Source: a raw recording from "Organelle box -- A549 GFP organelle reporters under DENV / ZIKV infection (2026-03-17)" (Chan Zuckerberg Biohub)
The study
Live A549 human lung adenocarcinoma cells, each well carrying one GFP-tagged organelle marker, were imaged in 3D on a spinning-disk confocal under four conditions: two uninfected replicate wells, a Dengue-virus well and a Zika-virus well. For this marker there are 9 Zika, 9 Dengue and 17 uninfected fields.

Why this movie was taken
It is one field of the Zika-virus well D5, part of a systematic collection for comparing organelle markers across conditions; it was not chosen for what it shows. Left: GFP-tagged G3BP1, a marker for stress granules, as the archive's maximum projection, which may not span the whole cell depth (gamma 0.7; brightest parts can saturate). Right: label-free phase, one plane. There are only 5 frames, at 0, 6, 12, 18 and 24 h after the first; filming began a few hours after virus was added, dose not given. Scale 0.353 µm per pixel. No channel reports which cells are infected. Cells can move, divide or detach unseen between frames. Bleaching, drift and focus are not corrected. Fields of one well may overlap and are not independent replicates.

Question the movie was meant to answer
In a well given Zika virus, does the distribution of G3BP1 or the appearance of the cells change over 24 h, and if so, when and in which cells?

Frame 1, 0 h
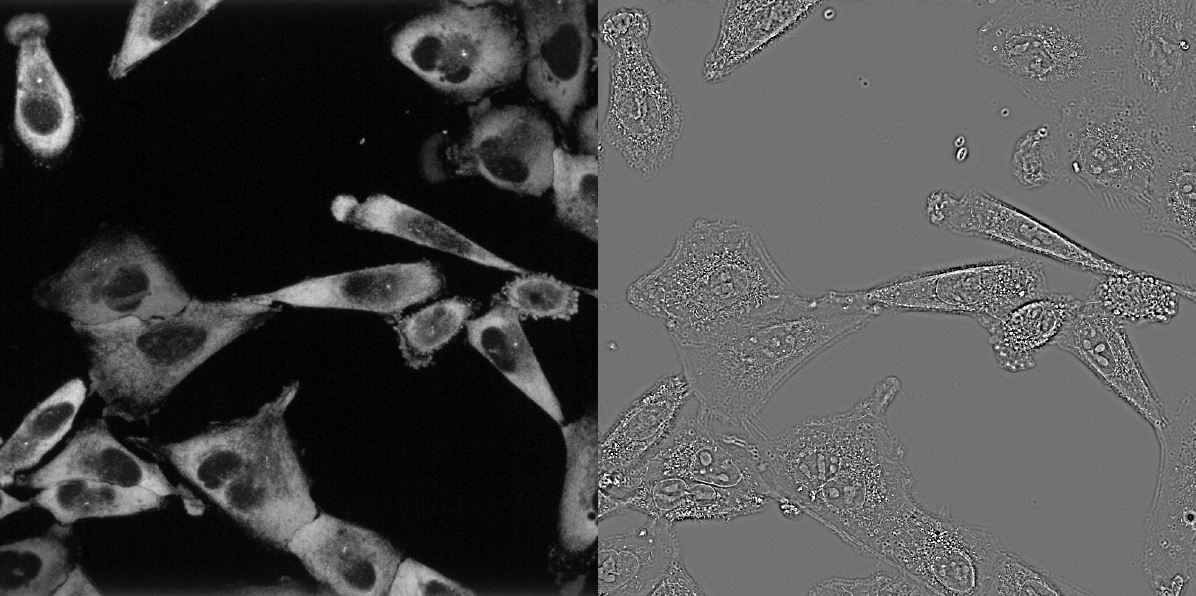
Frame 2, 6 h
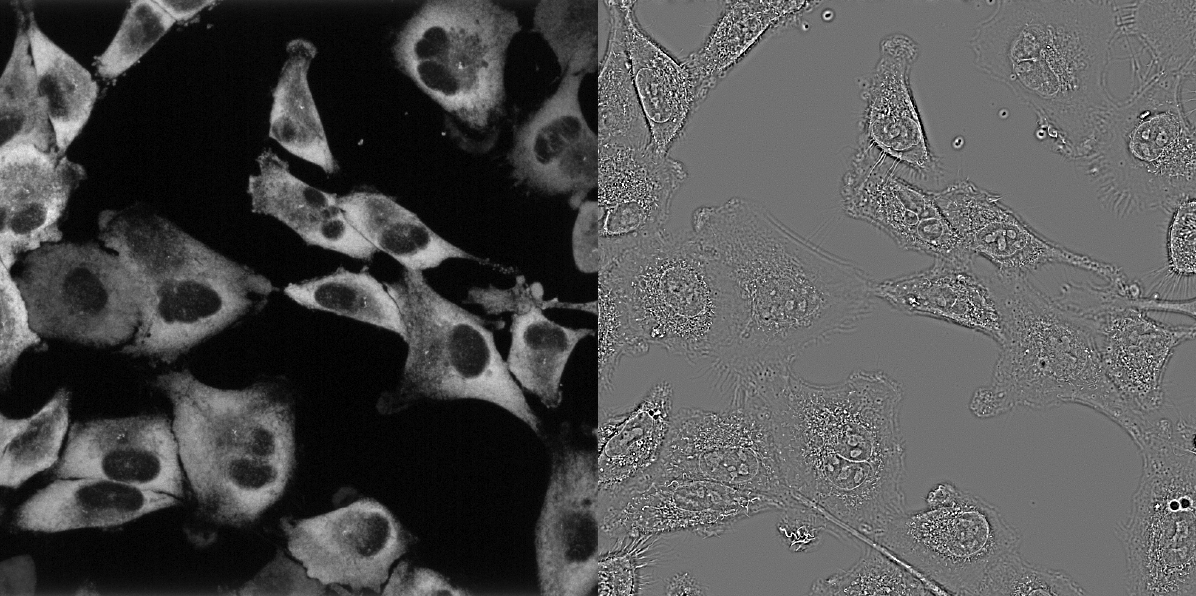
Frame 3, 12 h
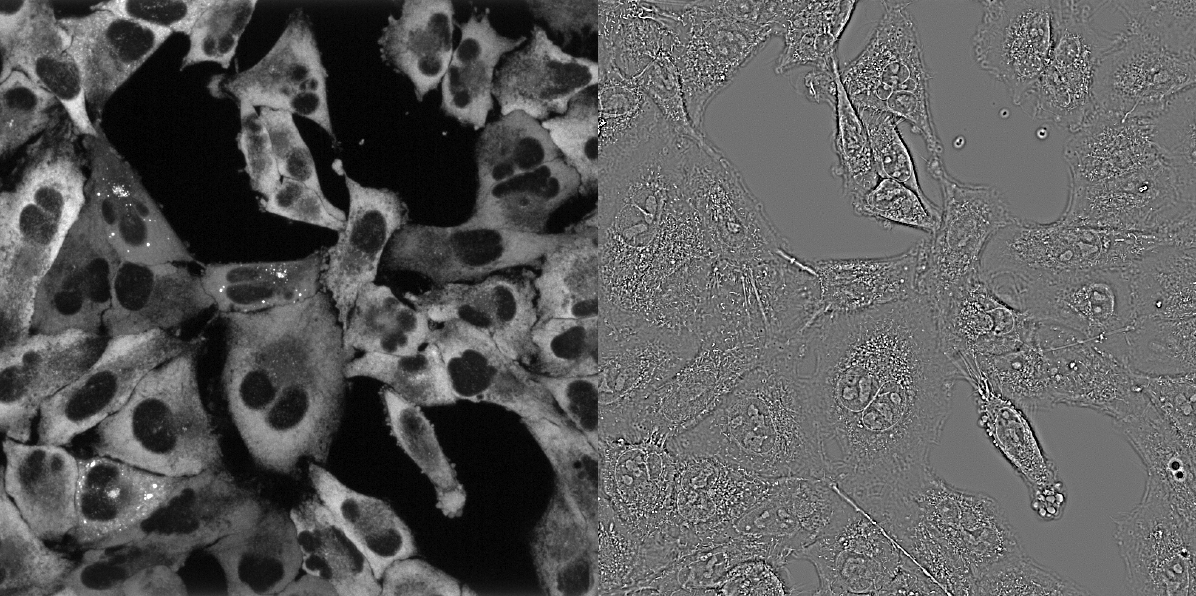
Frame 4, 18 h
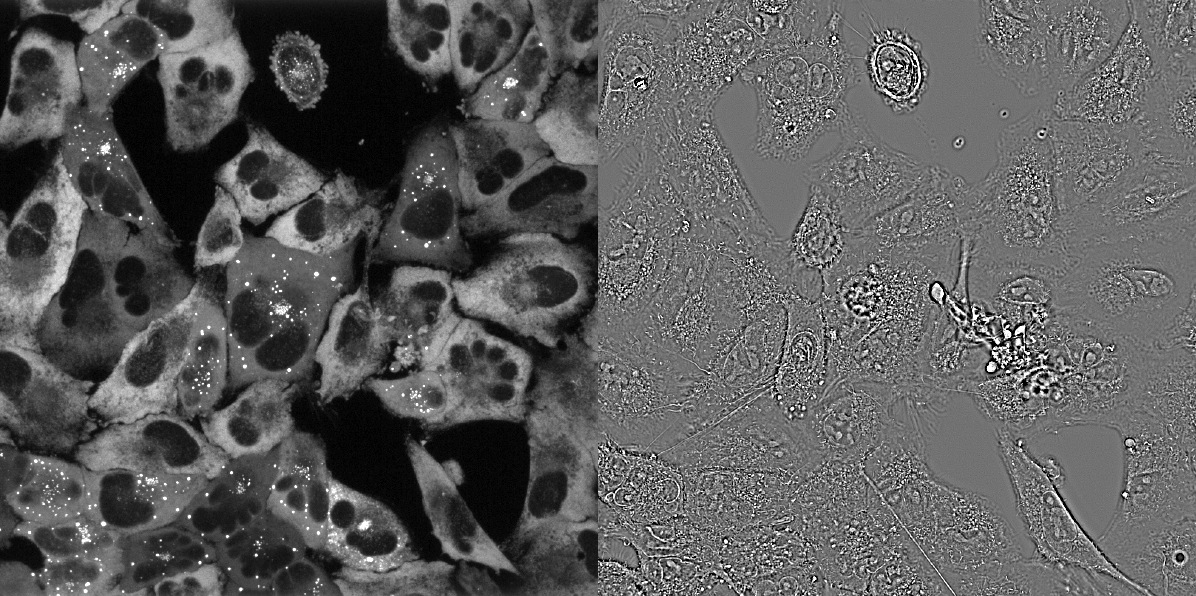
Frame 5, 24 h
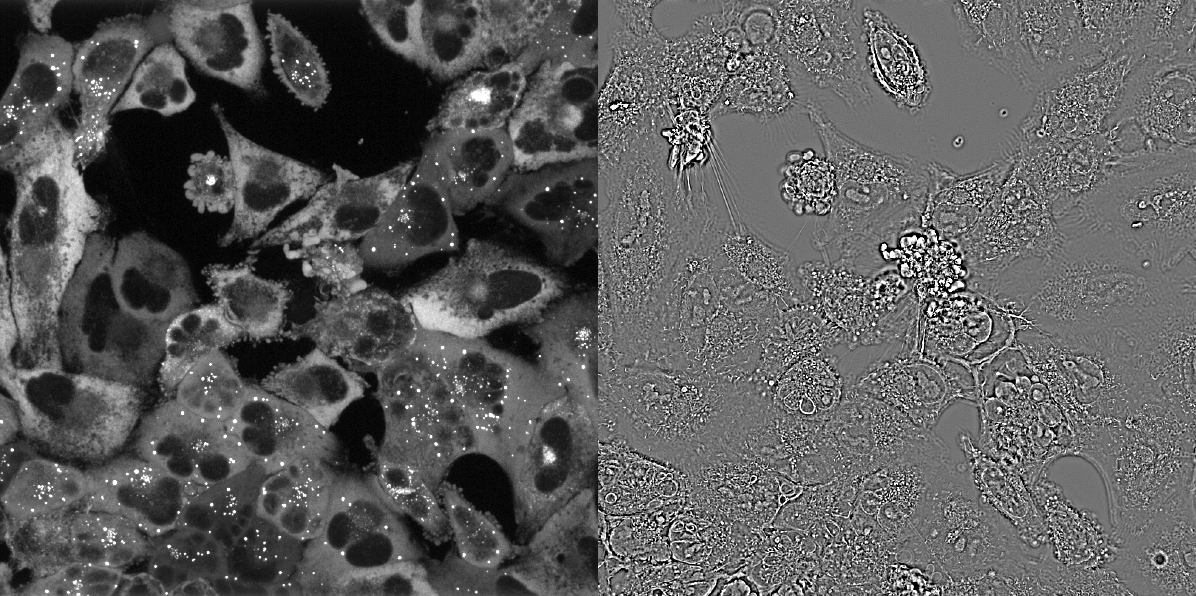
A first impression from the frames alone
One cell holds two populations of bodies: a tight juxtanuclear cluster of small puncta and larger scattered droplets. The cluster packs many tiny bodies closely without their visibly merging, while well-separated rounder bodies lie through the rest of the cytoplasm. Freely fusing droplets would be expected to coarsen fastest where they are crowded. Something near the nucleus may therefore hold small bodies apart, such as organelle membranes, microtubules or viral replication membranes, or this may be a different G3BP1 assembly. The projection could also hide merging or superimpose separate bodies.

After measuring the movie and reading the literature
Stress-protein spots swarm beside the nucleus after Zika
In some cells of a well given Zika virus the stress-granule protein G3BP1 forms one tight swarm of tiny spots near the nucleus as well as spots scattered through the cell, but these images do not show that the two groups are different bodies or that the swarm's spots are kept from fusing.

What cannot be tested comes first. Whether the swarm's spots fuse, what they contain, which organelle they sit on and whether these cells are infected cannot be read from five frames, 6 h apart, of one projected colour. The size contrast on which the fusion argument rests came out against the first reader in the cells named.

The layout itself is real. Cells in the Zika well show one dense swarm of G3BP1 spots near the nucleus plus scattered ones. Of 17 cell-frames selected for this look, 10 were more clustered than random placement allows, 5 tied and 2 fell below. The swarm was not measurably closer to the nucleus than most cytoplasm (median 61% nearer). Tight clusters numbered 0, 0, 2, 18 and 19 at 0 to 24 h. Both other Zika fields agree, one falling back at 24 h; the Dengue field has a few at 24 h. By eye neither uninfected field has one, although the detector made a few hits there on two odd cells. All Zika fields share one well.

Two populations are not established. Summed brightness is the same inside and outside (2.45 vs 2.31, p=0.43). In the triangular and binucleate cells swarm spots were brighter than scattered ones, and peak brightness was higher inside overall. In favour, swarm spots had fewer saturated pixels in 14 of 17 and were dimmer than scattered bodies pasted at the same positions in 12 of 17 (p=0.045, uncorrected). Gaps inside the swarm were raised in 11 of 17 and about a fifth of pasted bodies were lost, so merging would be missed. The maximum projection could stack separate bodies and exaggerate the hub; saturation enlarges isolated bodies to the eye.

The likeliest reading is one known kind of condensate, unevenly placed. Wild-type A549 cells meet double-stranded RNA with small spherical RNase L-dependent bodies that contain G3BP1 and can fuse, also reported in flavivirus infection. The hub may be the perinuclear replication zone, supported by G3BP1 in Zika replication complexes in liver cells but opposed by its lack of enrichment there in RNase L-knockout A549. A centrosome, Golgi or lysosome site is as likely; uninfected cells already carry a speck in that region.

The nearest paper opened is PMC7008361. What is left as new is the live spatial layout only; a recent study masked out the juxtanuclear zone for viral RNA puncta. No paper accompanies the data. Staining for dsRNA, NS3, ER and centrosome, with fast 3D imaging in wild-type and RNase L-knockout cells, would decide.

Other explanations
These overlap, so figures need not sum to 1.
(1) A distinct G3BP1 assembly on replication membranes. For: G3BP1 with Zika replication complexes in Huh7. Against: no G3BP1 enrichment in replication organelles in RNase L-knockout A549; no consistent brightness difference. 20%.
(2) A centrosome, Golgi or lysosome hub, perhaps growing from the tiny juxtanuclear speck seen in uninfected cells. Against: speck never followed into a cluster; no marker. 35%.
(3) GFP-containing or autofluorescent lysosomes. For: one colour only, compact site. Against: appears in the same cells as scattered bodies of similar brightness. 10-15%.
(4) Maximum projection through thick perinuclear cytoplasm stacking separate bodies. For: core gaps raised in 11/17. Against: hub a few µm wide rather than a broad gradient. Could strengthen every hub; 15% as sole cause. Needs the z-stack, not available.
(5) Membranes or microtubules holding bodies apart (first reader). Against: merging is hidden by blending, no dynamics, and no reliable size contrast to explain. 12%. Needs minute-scale 3D imaging and FRAP, not possible here.
(6) Saturation enlarging isolated bodies to the eye: contributes to the impression of 'larger droplets'; does not explain clustering.

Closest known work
Nearest: PMC7008361 (opened, passages): RLBs in A549, small, spherical, able to fuse, G3BP1 exchange like stress granules. Same: marker protein, cell line, small round bodies. Differs: poly(I:C); no hub-plus-scatter layout in the passages read.
PMC10830107 (opened, passages and flavivirus section): Zika/West Nile in RNase L-knockout A549; about 10% of Zika cells with stress granules at 24 h, G3BP1 not enriched in replication organelles, dsRNA aggregates adjacent to granules. Differs: fixed, knockout cells.
PMC6613768 (opened, passages): Zika in Huh7, G3BP1 with replication complexes and E protein. Differs: cell line; no two groups of puncta in passages read.
PMC11234502 (opened, passages and RLB section): review, RLBs in flavivirus infections, sequestering sfRNA; no hub there. Its primary sfRNA paper was not found.
PMC13336449 (opened, passages): sfRNA condensates; masked out the juxtanuclear replication zone. Differs: sfRNA, zone excluded.
PMC10754076 (opened, passages): perinuclear Zika replication compartments; microtubule-independent. No G3BP1 passage returned.
PMC9388085 (opened, passages): dsRNA-induced foci separate from RLBs. PMC8177694 (opened, passages): RNase L, no RLB layout. PMC13426940 (not opened): adenovirus RLB-like granules.
Left as new: only the live-cell spatial layout, one hub plus scatter, in Zika-exposed A549.

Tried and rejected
First detector: missed faint cluster spots and its basin area is distorted by crowding; its chance test is kept, for brighter bodies only. Second: no brightness floor, so cytoplasmic texture mixes in; results reported because they go against the size contrast. Automated crowded-versus-lone comparison rejected: it found 'clusters' in every uninfected field. Local-density fraction did not separate wells. A check returned nothing and was rewritten as a check. Phase at the hub is granular with no discrete counterpart by eye, not quantified. Dimmer diffuse GFP in affected cells was seen, not tested. Not run: z-stack, marker, fusion or FRAP tests (no data); count of clusters per cell (no cell segmentation).

